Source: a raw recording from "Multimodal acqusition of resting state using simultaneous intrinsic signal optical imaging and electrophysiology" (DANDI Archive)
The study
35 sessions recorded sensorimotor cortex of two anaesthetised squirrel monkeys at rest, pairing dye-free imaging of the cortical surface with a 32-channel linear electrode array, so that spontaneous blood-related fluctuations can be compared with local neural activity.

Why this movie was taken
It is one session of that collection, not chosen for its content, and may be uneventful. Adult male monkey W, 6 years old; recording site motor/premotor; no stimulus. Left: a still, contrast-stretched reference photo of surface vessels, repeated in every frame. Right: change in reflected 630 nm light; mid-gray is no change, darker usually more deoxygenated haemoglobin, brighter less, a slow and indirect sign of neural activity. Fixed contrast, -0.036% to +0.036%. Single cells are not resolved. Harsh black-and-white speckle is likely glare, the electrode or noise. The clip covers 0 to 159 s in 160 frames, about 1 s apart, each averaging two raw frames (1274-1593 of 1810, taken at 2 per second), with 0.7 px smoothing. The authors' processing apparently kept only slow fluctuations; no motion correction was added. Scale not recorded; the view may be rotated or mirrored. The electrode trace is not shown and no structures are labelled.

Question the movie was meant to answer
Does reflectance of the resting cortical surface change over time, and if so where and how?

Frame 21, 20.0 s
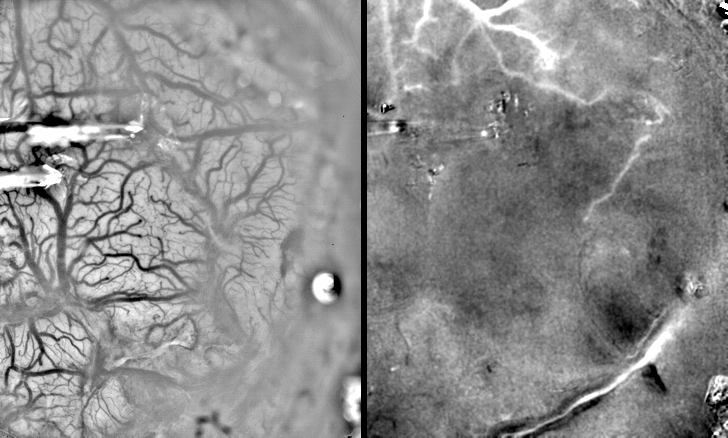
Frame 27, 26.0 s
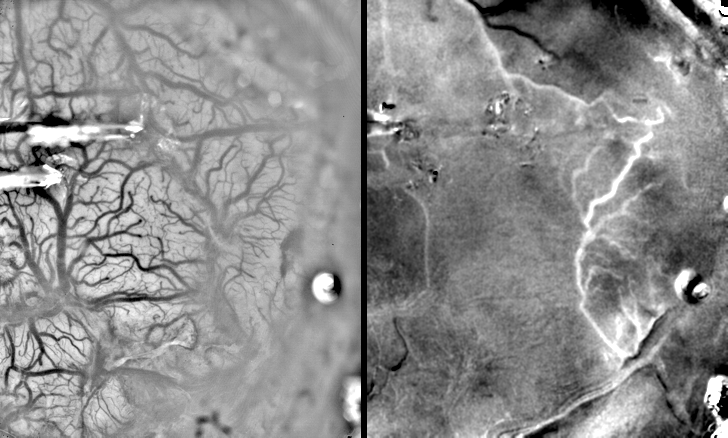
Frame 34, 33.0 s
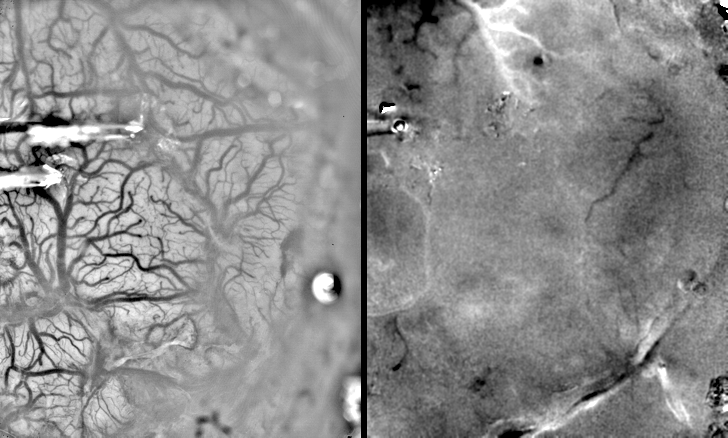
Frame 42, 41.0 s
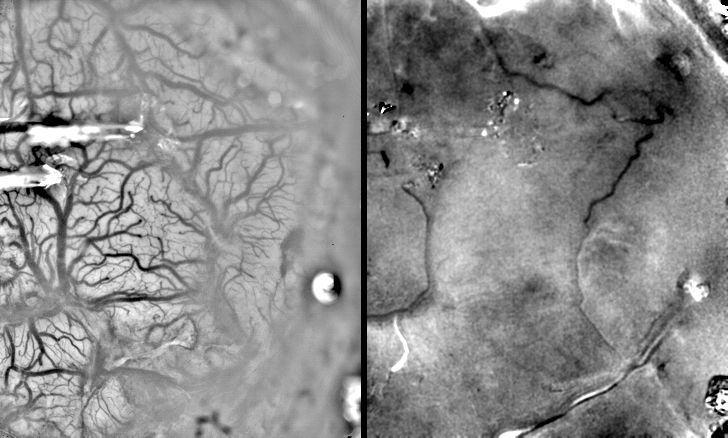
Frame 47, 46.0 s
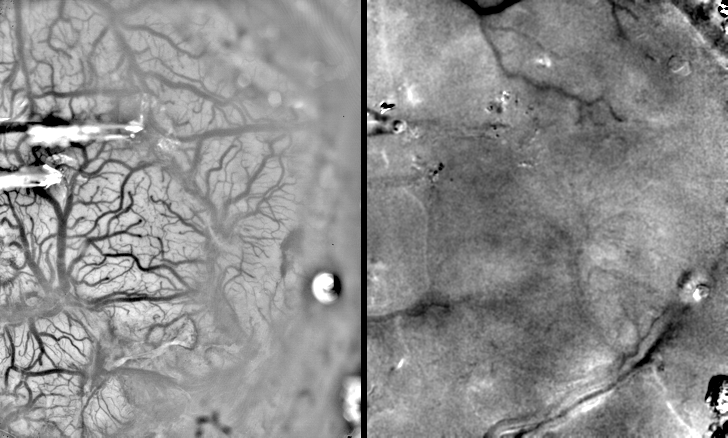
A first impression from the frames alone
The tangle behaves like a drainage divide whose signal takes one exit, the other, or both. Frames: both exits change together at 20-22 s (pale), 40 s (dark) and 81-82 s (pale). At 104-109 s darkness takes mainly the path to the upper tree. At 122-127 s the pale signal takes mainly the central branch, and at 145-149 s it favours the upper-tree path again. Established: surface veins can be joined by anastomoses. Inference: the divide could move or flow could reverse in a connecting vein, sending the same capillary outflow to different exits. Alternatively, two independent vessels merely lie close together in the tangle, or one is an artery. The notes describe bidirectional drainage but not a switching exit.

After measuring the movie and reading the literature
A looped brain vein shares signals two ways
On a resting monkey's brain surface, a looped vessel, probably a vein, seems to link two drainage trees, and its slow blood-related signals match one tree, the other or both, but the movies do not show which way the blood flows or that it ever switches.

What is missing comes first: blood flow direction, vessel type and continuity of the lumen were not measured, and the direct test of a switching exit cannot be run on these movies. Statistical stand-ins mostly went against switching.

The reader's description itself holds in all six epochs named. The tangle is mostly a looped vessel that appears to join the upper tree to the top of the central branch; a second session of the same monkey, rec_16217876, shows this path better. One side piece is often opposite in sign, so it is not one simple tube, and two separate vessels remain possible.

At 21 s the path is pale throughout, at 41 s dark. At 106 s the loop (-33 x 0.001%) and near upper tree (-22) are dark while the central branch below a junction is neutral (+2). At 125 s loop and central branch are pale and the upper tree is not; at 146 s the upper tree is favoured. The loop agrees with both ends in 39 of 81 active frames, upper only 20, central only 11; in 876, 53, 9 and 25 of 96. Counted as events, and allowing delays, only 2 of 15 match one end cleanly here and about 5 of 16 in 876.

Is the loop a divide feeding both ends? In this movie it leads both ends in 6 of 8 usable events, against 1 of 12 and 1 of 11 at control positions. After subtracting flanking tissue this drops to 4 of 9, and in 876 it is 3 of 10 and 1 of 9, near controls. The upper tree leads in 876 and at 18 and 28 s here. So a standing divide is plausible but not established.

Does the exit switch? One episode, about 100-113 s, is suggestive: a dark patch of cortex beside the top segment, dark vessel above the junction, nothing below, a 4.3 SD departure. Against surrogates with no switching the largest departure is ordinary (p=0.17). Window switching reaches p=0.02-0.07 here but 0.18-0.47 in 876, and flank tissue alone scores p about 0.01.

The slow filter, two-frame averaging and a 160 s excerpt limit timing and the number of events; clipping flattens peaks. Uniform filtering should not make adjacent vessel segments disagree, but local movement at the tangle was not excluded.

The nearest paper opened describes rerouted drainage through anastomoses after vein ligation in monkey choroid. What is left is a modest new example: a probable linking vein, in one monkey, sharing its signal with two trees. Constant flow fed by changing tissue explains it. Speckle or Doppler imaging between loop and junction would decide.

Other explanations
1. Moving divide or brief flow reversal (about 8%).
For: one event of 15 (about 100-113 s) decouples top from low by 4.3 residual SD; window switching in 872 p=0.020-0.074 across four versions, uncorrected.
Against: amplitude-split p=0.59 and 0.11 in 872; 876 switching p=0.18-0.47, amplitude split p=0.79 and 0.91; plain flank tissue in 876 gives p=0.008-0.010, so the statistic is not specific to vessels; largest-residual test p=0.17 and 0.39 in 872 and p=0.34 in 876.
2. Two or more separate vessels crossing or ending in the tangle, sharing regional activity (about 20%).
For: antiphase piece, overlying broad vessel, faint stretch, poor focus.
Against: near-continuous path in 876, loop-top r above 0.9.
3. Artery or diameter wave (about 8%).
For: nearly simultaneous change over long stretches; single wavelength cannot separate oxygenation from volume.
Against: dark trunk in the reference with stream-like filaments.
4. Motion, focus or processing artefact (about 4%). The authors' temporal filter can broaden events and create rebounds, and averaging two raw frames limits lags to roughly 1 s; neither makes neighbouring segments differ if applied alike. Local movement may make the paired black/white edges at the tangle.

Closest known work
Nearest opened: PMC9436071 (passages). Monkey choroid: drainage separated by watershed zones is rerouted through venous anastomoses after vein ligation; its introduction cites retrograde flow in anastomotic veins in patients. Same: a divide with alternate exits. Differs: eye, forced by ligation, days, angiography.
- PMC10622145 (passages opened): 630 nm imaging of macaque motor cortex; major vessels darken with timing distinct from tissue patches. Differs: awake task, vessels masked in the ROIs, no divide.
- PMC11931294 (passages opened): mouse draining vein falls in haemoglobin before whisker vessels rise. Differs: locomotion, no anastomosis.
- PMC12411274 (passages opened): measures venous flow direction in mouse; shows the missing measurement.
- PMC8298457 and PMC8606530 (not opened, search openings): pulsatile anastomotic choroidal veins; interconnected posterior fossa veins.
What is left as new: a dye-free example, in one squirrel monkey, of a linking cortical vessel whose slow signal matches either tree. Spontaneous exit switching was not found in print, but is not shown here either. Ten title/abstract searches only.

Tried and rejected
- Outward-lead test with controls: 6 of 8 in 872 core, but 4 of 9 after flank subtraction and 3 of 10 and 1 of 9 in 876; my earlier wording that the loop usually leads was too wide and is withdrawn beyond this movie.
- Lag slope per event along the branch: whole-record +0.82 s/100 px core, +0.43 core-flank, but window signs are unstable; 98-115 s unusable.
- Fixed breakpoint search: does not settle fixed versus moving divide.
- Stationary surrogates: borderline in one movie, null in the other.
- Width by event: narrower below the junction at 122-126 s (6.5 to 3.5-4.5 px), compatible with merging streams, not decisive.
- Not run: frame-to-frame registration; independent animals; flow imaging.

